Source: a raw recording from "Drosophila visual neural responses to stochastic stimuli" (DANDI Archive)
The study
The authors alter ion channel expression in single cell types of the fly's motion-detection circuit and ask how the timing of excitatory and inhibitory inputs relates to the speed tuning of motion detection. The direction-selective T4 cells (light edges) receive excitation from Mi1 and Tm3 and inhibition from Mi4 and CT1.

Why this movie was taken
It is one of many recordings made to measure visual responses of individual cell types in control and manipulated flies. This is a female control fly (Mi4_GC6f, no manipulation listed); the file set also includes a fly with cacophony RNAi in Mi4. Mi4 neurons in the optic lobe of the living fly express GCaMP6f (brighter when calcium rises), imaged by two-photon at 930 nm. One grayscale panel; no structures are labelled. The clip is an excerpt (raw frames 2173-2952 of 11577), 4 raw frames averaged per movie frame, about 0.31 s apart, 0 to 59.69 s, assuming 13 Hz (the series header says 3 Hz, taken to be an error). Averaging hides faster changes. Light smoothing, fixed contrast, 2x enlargement; scale not recorded, orientation may be rotated or mirrored. Frames appear already motion-corrected, so black margins and jumps can occur; stripes or uniform flicker are probably stray stimulus light. Visual stimuli were used in the session, but their content and timing in this clip are not stored. The clip was not chosen for its content and may be uneventful.

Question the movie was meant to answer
Does Mi4 calcium fluorescence change during a session with visual stimuli, and if so where and with what time course?

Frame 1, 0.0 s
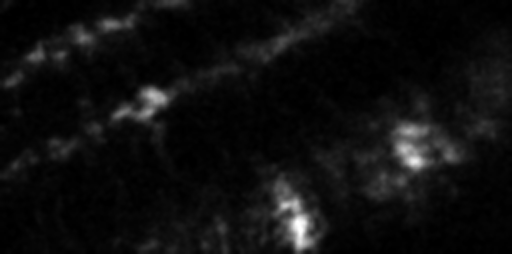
Mi4 neurons are columnar interneurons of the fly's medulla, repeated across the retinotopic map so that each reports on a small patch of visual space. From other work, they are GABAergic, arborize in distal medulla layers and again proximally, including M10, and contact the base of T4 dendrites (PMC6338461, PMC5435463). They carry a delayed light signal compared with the faster Mi1 and Tm3 excitation (PMC9115102), and that difference in place and timing helps make T4 direction selective. Calcium entry, partly through voltage-gated channels such as cacophony, probably couples Mi4 depolarization to GABA release. GCaMP6f follows that calcium, and this control fly shows how it behaves with no listed manipulation.

At this moment, labelled processes form two thin, roughly parallel beaded bands, and beyond them a row of broader clumps that ends in a diffuse patch. Two other control flies of this dataset show the same plan: two thin bands, then a broad layer of column-sized clumps, joined by fine crossing processes. The bands are therefore probably the distal Mi4 arbor strata, and the clumps, one of them ring-shaped, the proximal terminals around M8 to M10 rather than off-target cells. One cluster in the second band outshines its neighbours. A single frame cannot separate high calcium from dense sensor expression or good focus, so this pattern is a reference, not evidence of a visual response.

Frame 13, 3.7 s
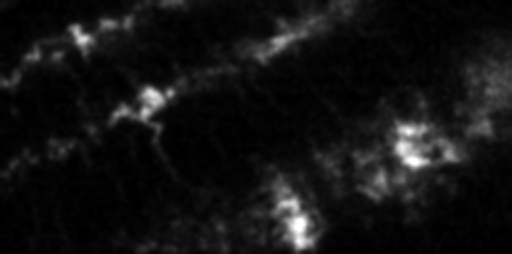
Mi4 calcium probably rose in a subset of arbors at the end of this interval, after about three seconds without a sustained trend. Between 3.1 and 3.7 s, GCaMP6f roughly doubled together in one varicosity cluster of the first band, a distant stretch of the second band and the diffuse end of the clump row, and rose by about two fifths in the ring-shaped clump. The brightest cluster in the second band and the other clump changed much less. That patchiness argues against uniform stray light and would fit some columns being depolarized more than others, perhaps by light falling on their part of visual space. With only one elevated time point and no stimulus record, slight movement in depth remains possible, and the decay is unknown.

A thin neurite leaving the brightest cluster also became clearer by 0.6 s, more likely through better focus than through calcium. It extends away from the first band toward the row of clumps, as expected of a columnar Mi4 axon running from a distal arbor to its proximal terminal, which supports the layer assignment.

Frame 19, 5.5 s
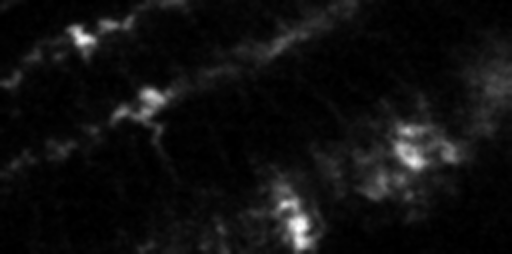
Mi4 calcium probably fell back in most of the arbors that had brightened by 3.7 s, with one of them peaking later than the rest. GCaMP6f faded in the distant stretch of the second band, the ring-shaped clump and the diffuse end of the clump row. The decline was gradual and uneven: the diffuse region still glowed at 4.6 s and was clearly dimmer by 5.5 s. By contrast, the brightest varicosity cluster of the first band kept climbing, by more than half, until 4.3 to 4.6 s, and although it then lost about a quarter of its signal it still stood above its 3.7 s level at 5.5 s. The second-band cluster followed the fall.

These staggered courses fit columns receiving different input histories and argue against a uniform light artifact. Since the thin neurite and band outlines mostly persist, a large focus shift is unlikely, though small depth changes remain possible. A fade over one to two seconds is slower than GCaMP6f alone usually imposes, so calcium itself probably declined slowly, in keeping with Mi4's delayed, sustained signalling known from other work. Without stimulus timing, a visual cause is still a guess.

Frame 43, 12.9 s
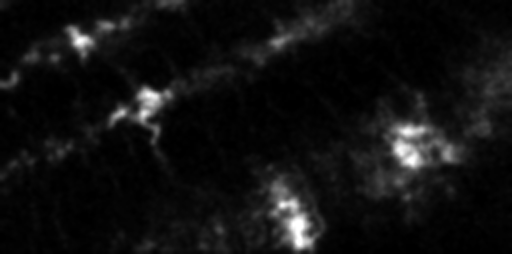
Calcium in several Mi4 arbors probably kept falling until about 7 to 8 s, then rose again. The main first-band cluster, the distant second-band stretch, the ring-shaped clump and the second-band cluster were all dimmest then and brighter by 9.8 to 10.5 s. After that, the first-band cluster and the distant stretch dipped near 12.0 s. The first-band cluster then regained its 10.5 s level by 12.9 s, the distant stretch recovered only partly, and the ring-shaped clump ended brighter than it began.

The second-band cluster rose by about half, nearly as much as the ring-shaped clump, so it takes part in this rise. Beads at the opposite end of the second band stayed constant, so a uniform light change is a poor explanation. A shared visual drive, weighted differently across columns, could produce this pattern, but two rises do not establish a stimulus rhythm. The second-band cluster and its neurite changed shape slightly and the other clump shared the dip and recovery more weakly, while the patch beside the ring-shaped clump faded as the clump brightened. Small depth shifts may therefore contribute.

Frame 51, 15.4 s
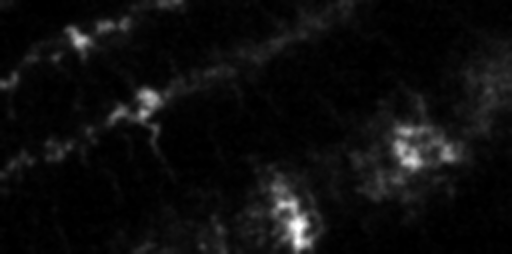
Calcium probably declined gradually across most of the active Mi4 arbors. GCaMP6f in the distant second-band stretch was still elevated at 13.8 s, then faded and left only a faint strand by 15.4 s. The main first-band cluster flickered and lost about a third of its signal. The ring-shaped clump also faded over the same two seconds, mainly in its lobes nearer the bands, while its far lobe held steady. The diffuse region beyond it glowed most around 13.8 s before dimming.

Beads at the opposite end of the second band did not change, so the fall is confined to part of the labelled array. Because position along a medulla layer maps visual space, this could mean that input was falling in some columns only. If the clumps are Mi4 terminals around M10, lower calcium there would probably weaken GABA release onto T4.

The second-band cluster also dimmed by about a third and lost part of its outline, so it may share the calcium fall, with a small depth change or tilt contributing. This is a second slow fall in the distant stretch, still without a known stimulus.

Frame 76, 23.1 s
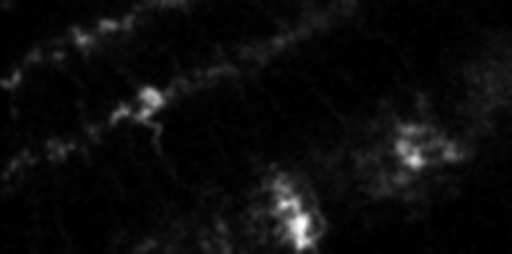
Calcium probably settled to a lower level in several Mi4 arbors after one more modest rise. Around 17.8 s, GCaMP6f brightened in the distant second-band stretch, the ring-shaped clump and the diffuse region beyond it. The diffuse region and the main first-band cluster then dimmed by 19.1 s, and the ring-shaped clump followed more slowly, still bright at 19.1 s but weaker by 20.6 s. They stayed low to 23.1 s without a comparable rebound, so earlier rises do not continue at a steady rhythm here.

The beads beside the main first-band cluster largely kept their signal and the other clump even brightened slightly, which argues against bleaching or a uniform light change. The second-band cluster joined the decline, losing about a third of its signal by 21.2 s, but recovered by 23.1 s. Column-specific loss of depolarizing drive is a plausible cause, and GABA release from the quieter terminals would probably fall too. However, the first-band cluster also lost its upper lobe and the second-band cluster became rounder, so a small depth shift may exaggerate the drop.

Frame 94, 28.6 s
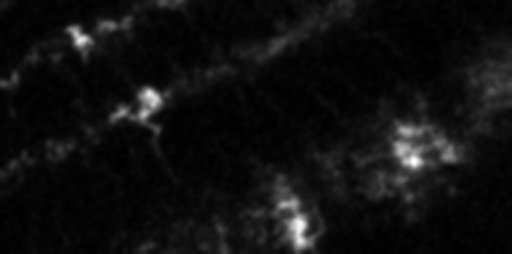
Calcium probably rose again, fairly abruptly, in the same subset of Mi4 arbors that brightened near 3.7 s, ending the quiet stretch. Until 27.7 s GCaMP6f stayed low apart from a brief lift in the ring-shaped clump near 23.7 s and a slower one in the diffuse region, which peaked near 25 s. By 28.6 s the main first-band cluster, the distant second-band stretch, the ring-shaped clump and the diffuse region had all brightened within about a second. The rise was some 50 to 70 percent, and in the distant stretch it fell well short of the earlier ones.

That recurring grouping suggests a shared drive, perhaps light reaching particular columns, and the rise is quicker than most of the earlier falls. Beads beside the first-band cluster dimmed slightly and those at the opposite end of the second band held steady, so the change is not uniform stray light. The second-band cluster gained about a third and its neurite changed outline, so it may share the drive, or a small depth shift may mimic part of this, including the return of the first-band cluster's upper lobe. The other clump went its own way, losing about a fifth of its signal between 23 and 27.7 s. Whether the rise lasts is not yet visible.

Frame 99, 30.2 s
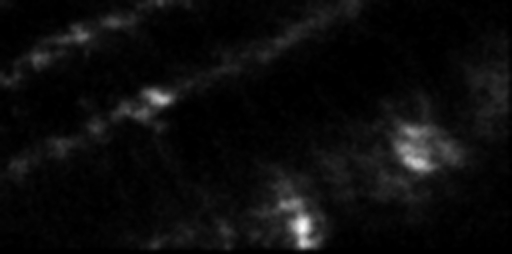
Calcium in the recently activated Mi4 arbors probably fell back within about a second, so the rise seen at 28.6 s was brief. GCaMP6f in the main first-band cluster peaked around 28.6 to 28.9 s and dropped clearly by 29.2 to 29.5 s. The ring-shaped clump and the diffuse region beyond it faded over the same period, and both recovered slightly by 29.8 s. The second-band cluster dimmed less, the other clump stayed bright, and the thin neurite kept its outline, so a focus change is a poor explanation for this part. The fall is faster than most earlier ones and near the sensor's own decay, which would fit a short depolarization ending, though its trigger is unknown.

Between 29.8 and 30.2 s the tissue itself probably moved, perhaps as the fly shifted. The neurite nearly vanished, both clusters changed shape and the first band's beads rearranged together, with a dark margin appearing at the image edge. Brightness at 30.2 s therefore cannot be read as calcium.

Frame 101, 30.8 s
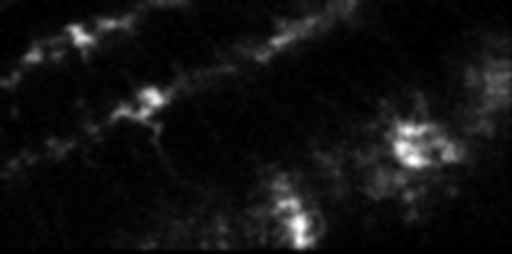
The tissue probably settled back near its earlier position, so most of this interval reflects Mi4 arbors returning to the imaged plane rather than calcium entering them. At 30.5 s the beads had sharpened but remained rearranged, and a thin neurite followed a different, curved course. By 30.8 s the second-band cluster had regained its two-lobed form and attached neurite, and the main first-band cluster had reappeared. A brief body or brain movement that relaxed within about a second would fit.

Calcium may also be elevated in part of the population. The distant second-band stretch, the ring-shaped clump and the diffuse region beyond it are all brighter at 30.8 s, the same grouping that rose near 3.7 and 28.6 s. The diffuse region should depend less on exact focus than fine beads do, which hints at real activity. Fly movement and visual drive could coincide, but only signal that persists in the restored plane could support a calcium rise.

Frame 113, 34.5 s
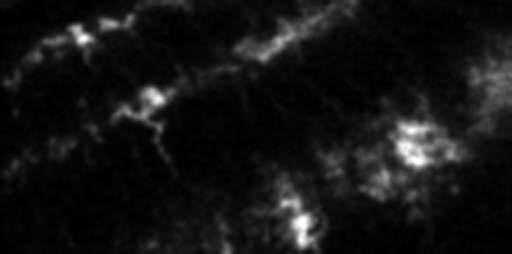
Calcium probably stayed raised in the recurring group of Mi4 arbors after the tissue settled, and then spread further along one layer. GCaMP6f dipped at 31.4 s in the distant second-band stretch, the ring-shaped clump and the main first-band cluster, but all three had recovered by 32.0 to 32.3 s, and the diffuse region brightened with them. The signal therefore persisted in the restored plane, which supports a real calcium rise. The first-band cluster dipped once more until 33.2 s and rebrightened by 33.8 s. From then to 34.5 s the end of the distant stretch nearer the bright second-band cluster roughly doubled, and patches beside the ring-shaped clump gained more than half, perhaps because neighbouring columns were recruited.

The second-band cluster changed little and the other clump did not rise, so patchy depolarization fits better than stray light. However, the first band's beads rearranged slightly and the neurite sharpened after 30.8 s, so residual depth drift may contribute. Faint strands cross between the bands and on to the clump row, several running from the distant stretch toward the ring-shaped clump and its patches. They are probably columnar Mi4 axons, so parts of this group may be distal arbors and proximal terminals of the same columns.

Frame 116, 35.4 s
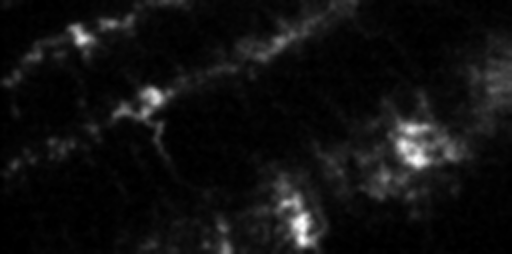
Calcium probably began falling in the recently active Mi4 arbors after about 34.8 s, making the latest rise short-lived. GCaMP6f held in the distant second-band stretch, the ring-shaped clump and the diffuse region until then. All three dimmed by 35.1 s, and by 35.4 s the distant stretch had lost about two fifths of its signal, the diffuse region about a third and the clump about a fifth. The end of the distant stretch nearest the second-band cluster, which had lit up last, lost much of its signal, so any recruitment of neighbouring columns was brief. A sub-second drop resembles the fall after 28.6 s and could be the sensor's decay once depolarizing drive weakened.

The main first-band cluster faded only slightly, although beads beside it dimmed. The second-band cluster, its neurite and the other clump kept their shape and most of their brightness, and beads at the opposite end of the second band held steady. This makes a large focus shift or uniform light change unlikely, but a slight tilt could still contribute, and no stimulus can be assigned.

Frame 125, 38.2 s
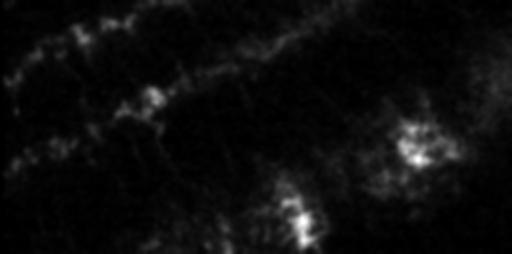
Calcium probably kept declining in the recently active Mi4 arbors, on different time courses. In the distant second-band stretch, most of the GCaMP6f loss came by about 36 s, after which the signal stayed low. The main first-band cluster faded steadily from 35.7 to 37.5 s. This two-second fall is slower than the drop after 28.6 s and probably slower than sensor decay alone, so calcium there may have cleared slowly as depolarizing drive waned, consistent with Mi4's sustained signalling. The patches beside the ring-shaped clump and the diffuse region also dimmed, while the clump itself lost less.

Beads at the opposite end of the second band held their signal or brightened slightly, and the other clump stayed bright, which argues against bleaching or a uniform light change. However, the second-band cluster also dimmed and became less rounded, its neurite had faded by 38.2 s, and faint crossing strands appeared between the bands. A slow depth drift therefore probably exaggerates the decline in these two clusters.

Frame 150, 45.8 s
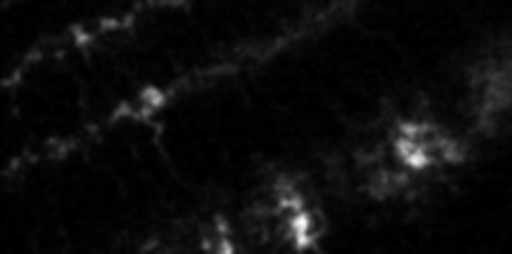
Calcium probably reached a low point in the ring-shaped clump and distant second-band stretch between about 40 and 42.5 s, after a brief lift near 39.1 s, then rose by 43.4 s. GCaMP6f in the clump recovered across most of its lobes by 43.4 s, gaining about half, and weakened again by 45.8 s. The distant stretch recovered only slightly and faded sooner. The diffuse region also rose by 43.4 to 43.7 s but stayed elevated, so these areas share an onset more than a decay. A common depolarizing drive that outlasts in some processes would fit. The clump and diffuse region are probably proximal Mi4 terminals, so GABA output there could have outlasted the change in the distal arbors.

The second-band cluster also brightened at 43.4 s and its neurite returned, which supports the earlier suspicion that depth drift had dimmed them, although it may share the drive. A small process beside the other clump became brighter and stayed so, while that clump lost about a fifth of its signal after 43.4 s. This could be local calcium or a process entering focus. No stimulus can be assigned.

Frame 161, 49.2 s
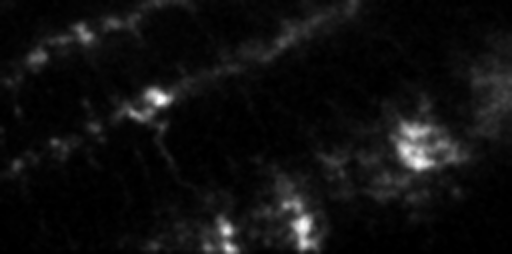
Mi4 calcium probably stayed fairly steady or sagged slightly until about 48.3 s, then began rising in the recurring group just before the tissue moved. GCaMP6f in the ring-shaped clump weakened around 47.4 to 48.3 s. By 48.9 s the clump, the distant second-band stretch and the second-band cluster had all brightened, and the diffuse region slightly, while the first band and the clusters still largely kept their outlines. All had brightened further by 49.2 s, the diffuse region by about two fifths overall.

In that last step the first band's beads rearranged, the second-band cluster became more compact and brighter, and a faint patch emerged between the two clumps. A shift bringing different Mi4 varicosities into the plane explains these shape changes better than calcium entry does. The onset before the rearrangement, and the share taken by the diffuse region, which depends less on exact focus, make a modest calcium rise plausible underneath the movement. Only persistence in a stable plane would support it firmly.

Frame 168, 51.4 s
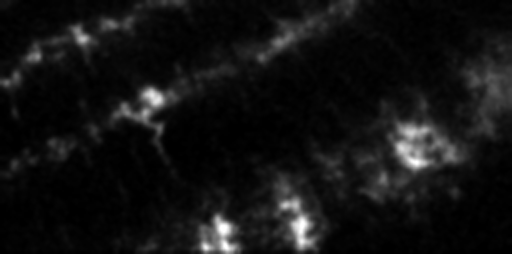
Much of the change over these two seconds is probably a slow drift of the tissue through the imaging plane, on top of Mi4 calcium that stayed raised. In the second-band cluster, the side branch and the base of the neurite became crisper by 51.4 s while the bright lobe became rounder. Beads at one end of the first band emerged from about 49.5 s, were brightest near 50.2 s and then partly faded. Resolving fine branches and different beads this way suits a changing depth better than calcium entry, which would brighten processes without redrawing them.

The small process beside the other clump roughly doubled and broadened into a bright cluster between 49.2 and 50.2 s, then stayed bright. It lies in the same row as the clumps, so it is probably another column's proximal Mi4 terminal entering focus. The ring-shaped clump kept the signal it had gained at 49.2 s, and the distant second-band stretch and the diffuse region each gained a further third or more. Sustained calcium in this recurring group is therefore likely, but the plane is not stable enough to measure it.

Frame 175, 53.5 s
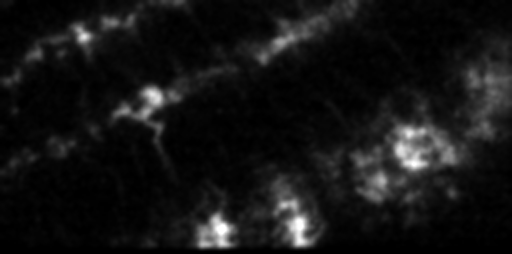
Calcium probably began rising again near 53.2 s in the recurring group of Mi4 arbors and neighbouring labelled structures, after a slight sag. GCaMP6f in the ring-shaped clump and distant second-band stretch weakened gradually from about 52.0 s, then recovered by 53.5 s. The patches between the two clumps' territories started brightening around 52.9 s and gained most by 53.5 s, while the diffuse region lifted from 53.2 s. The main first-band cluster also brightened slightly at the end, although beads farther along that band dimmed.

Here the second-band cluster, its side branch and its neurite largely kept their form, and the cluster did not brighten, so a large focus jump or uniform stray light fits poorly. A shared depolarizing drive to some columns is more plausible than at 49.2 s. Still, a growing dark margin shows the tissue is drifting sideways, and some depth change may accompany it. With the rise only just visible, its duration and any link to a stimulus remain open.

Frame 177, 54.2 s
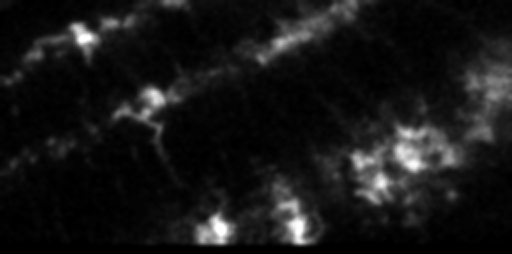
Calcium probably kept rising in part of the recurring group, so the increase that began near 53.2 s lasted at least a second. GCaMP6f climbed steadily in the patches beside the ring-shaped clump, and the main first-band cluster nearly doubled by 54.2 s. The distant second-band stretch and the diffuse region gained about a quarter. The clump itself had already levelled off, with some of its rim dimming slightly as the patches brightened, so these neighbouring processes probably follow different time courses, whatever drives them.

The second-band cluster and the other clump hardly changed, which again argues against stray light. The neurite kept its course, so any focus change is small. Still, the first-band cluster regained its upper lobe, the clump's lobes were redrawn and a thin strand between the second-band cluster and the distant stretch faded. A slight depth shift therefore probably adds to the apparent calcium rise, most of all in the first-band cluster.

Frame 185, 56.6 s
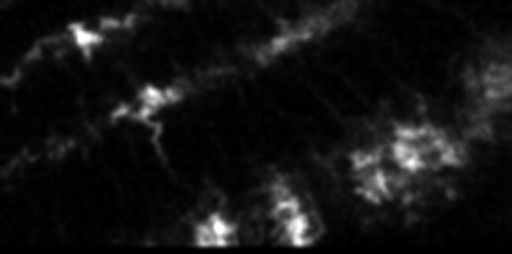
Calcium probably stayed high across the recurring group for close to two seconds and only began to ebb near the end of this interval, which fits Mi4's known sustained signalling. GCaMP6f in the main first-band cluster rose a little further by 54.5 s and held near that level to 56.3 s. The distant second-band stretch slipped slightly by 54.8 s, then held until about 56.0 s and fell by about a quarter in the next 0.6 s. The diffuse region held to about 56.0 s and was clearly dimmer by 56.3 s. The patches beside the ring-shaped clump lost about a quarter of their signal over the interval, mostly late, and the clump itself about a tenth. A shared rise, a plateau and an uneven decay again suggest that drive or calcium clearance differs between processes.

The second-band cluster's round lobe split into smaller beads by 55.1 s, and a thin process in the first band sharpened, so a slight depth shift probably contributes. However, the neurite kept its course and the diffuse region depends less on focus, which leaves a real calcium decline the likelier cause there. No stimulus can be assigned.

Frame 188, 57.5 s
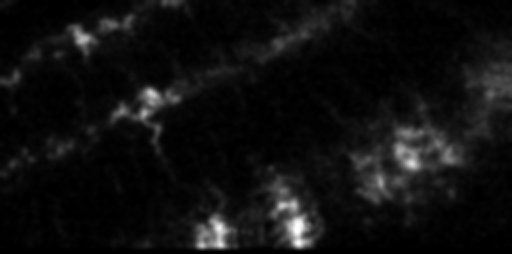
Calcium probably fell across the whole recurring group over about 0.9 s, ending the plateau that followed the rise near 53 s. GCaMP6f dropped step by step to about half in the main first-band Mi4 cluster, which largely kept its outline, and in the distant second-band stretch. The patches beside the ring-shaped clump lost about two fifths, mostly after 56.9 s. The clump, the diffuse region and the second-band cluster each lost roughly a quarter to a third. Processes that rose together near 53 s thus mostly fell together, but by different amounts, as if depolarizing drive were withdrawn from all of them and signal cleared unequally. Sensor decay could shape a fall this fast, so calcium's own clearance rate is not resolved.

The other clump stayed bright and beads at the opposite end of the second band held steady, which argues against stray light. The neurite did not change course, so a slight depth shift may exaggerate the fall but is unlikely to cause it. The trigger remains unknown.

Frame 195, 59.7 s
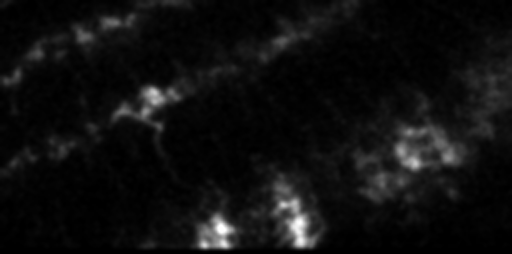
Calcium probably kept falling across the recurring group, more slowly than in the preceding second. GCaMP6f in the diffuse region dropped mainly between 57.8 and 59.1 s. The patches beside the ring-shaped clump faded from about 58.2 s, and the clump continued to a low near 59.1 to 59.4 s. The main first-band Mi4 cluster dimmed throughout, while the distant second-band stretch sagged until 59.4 s. This tail of one to two seconds fits slowly waning depolarization. The clump, the distant stretch, the diffuse region and the second-band cluster all brightened at 59.7 s, but one frame cannot establish a new rise.

The other clump stayed bright, which argues against bleaching or stray light. Beads at the near end of the first band sharpened and the second-band cluster's side branch became continuous with its neurite, so slight depth drift probably exaggerates the first-band loss. Over the clip, Mi4 calcium probably fluctuated patchily over seconds, but without stimulus timing these changes cannot be called visual responses.

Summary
Mi4 neurons are GABAergic columnar cells of the medulla. From other work, they carry a delayed light signal to T4 dendrites in M10 (PMC9115102, PMC6338461), and calcium entry probably couples depolarization to GABA release. Here GCaMP6f labels two thin beaded bands, probably distal arbor strata, and a row of broader clumps joined to them by fine columnar axons. Two other control flies show the same plan, so the clumps are probably the proximal terminals around M8 to M10.

Calcium probably fluctuated patchily over seconds. The main first-band cluster, the distant second-band stretch, the ring-shaped clump and the diffuse region beside it repeatedly brightened, though not always all together: near 3.7, 9 to 10.5, 17.8, 28.6, 31 to 34.5, 43.4 and 53 to 56 s. Falls were often staggered over one to two seconds, but quicker after 28.6, 34.8 and 56.6 s. Low stretches ran from about 20 to 27.7 s and 40 to 42.5 s. The bright second-band cluster followed many of these swings, whereas the other clump followed them only weakly and beads at the opposite end of the second band hardly changed. Tissue movement altered the signal at 30.2 to 30.5 s and at 49.2 s, and slow depth drift blurred several other changes.

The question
The movie answers this partly. Mi4 fluorescence changed, and some of that change is probably calcium. The distant second-band stretch and ring-shaped clump are weaker at 23.1 s, stronger at 35.4 and 51.4 s, and weaker again at 59.7 s. Between its lowest and highest points, signal changed four- to fivefold in the distant stretch, the first-band cluster and the diffuse region, and about twofold in the ring-shaped clump and the second-band cluster. Rises took roughly one second, the largest was followed by a plateau of about two seconds, and falls took from under one to a few seconds. The steady opposite-end beads argue against bleaching or uniform stray light. Changing bead and branch shapes mean that depth shifts contribute, so amplitudes are upper estimates. Without stimulus timing, no change can be called a visual response, and no latency can be measured.

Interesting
1. Distal arbors and proximal clumps brightened together, and axons run from the distant stretch toward the ring-shaped clump and its patches, so part of the group may be the same columns seen at two depths. They often dimmed at different rates. Moderately sure of the pattern, unsure of the cause. Test: map receptive fields with timed local flashes, alongside a calcium-insensitive reference fluorophore.

2. The rise at 28.6 s preceded tissue movement by over a second, and several arbors began brightening just before the 49.2 s shift. Behavioural state may modulate Mi4, as octopamine changes the gain of another fly motion-vision neuron (PMC4331282). Low confidence: two events, other rises came without movement, and movement itself alters brightness. Test: film the legs, image in darkness, and block octopamine signalling.

3. A structure beside the other clump, faint at 23.1 s, became a bright cluster between 49.2 and 50.2 s and remained so at 59.7 s, without the fluctuations of the recurring group. It is probably another column's proximal terminal entering focus; sustained calcium is less likely. Test: fast volumetric imaging with a reference fluorophore, then anatomical tracing to identify it.

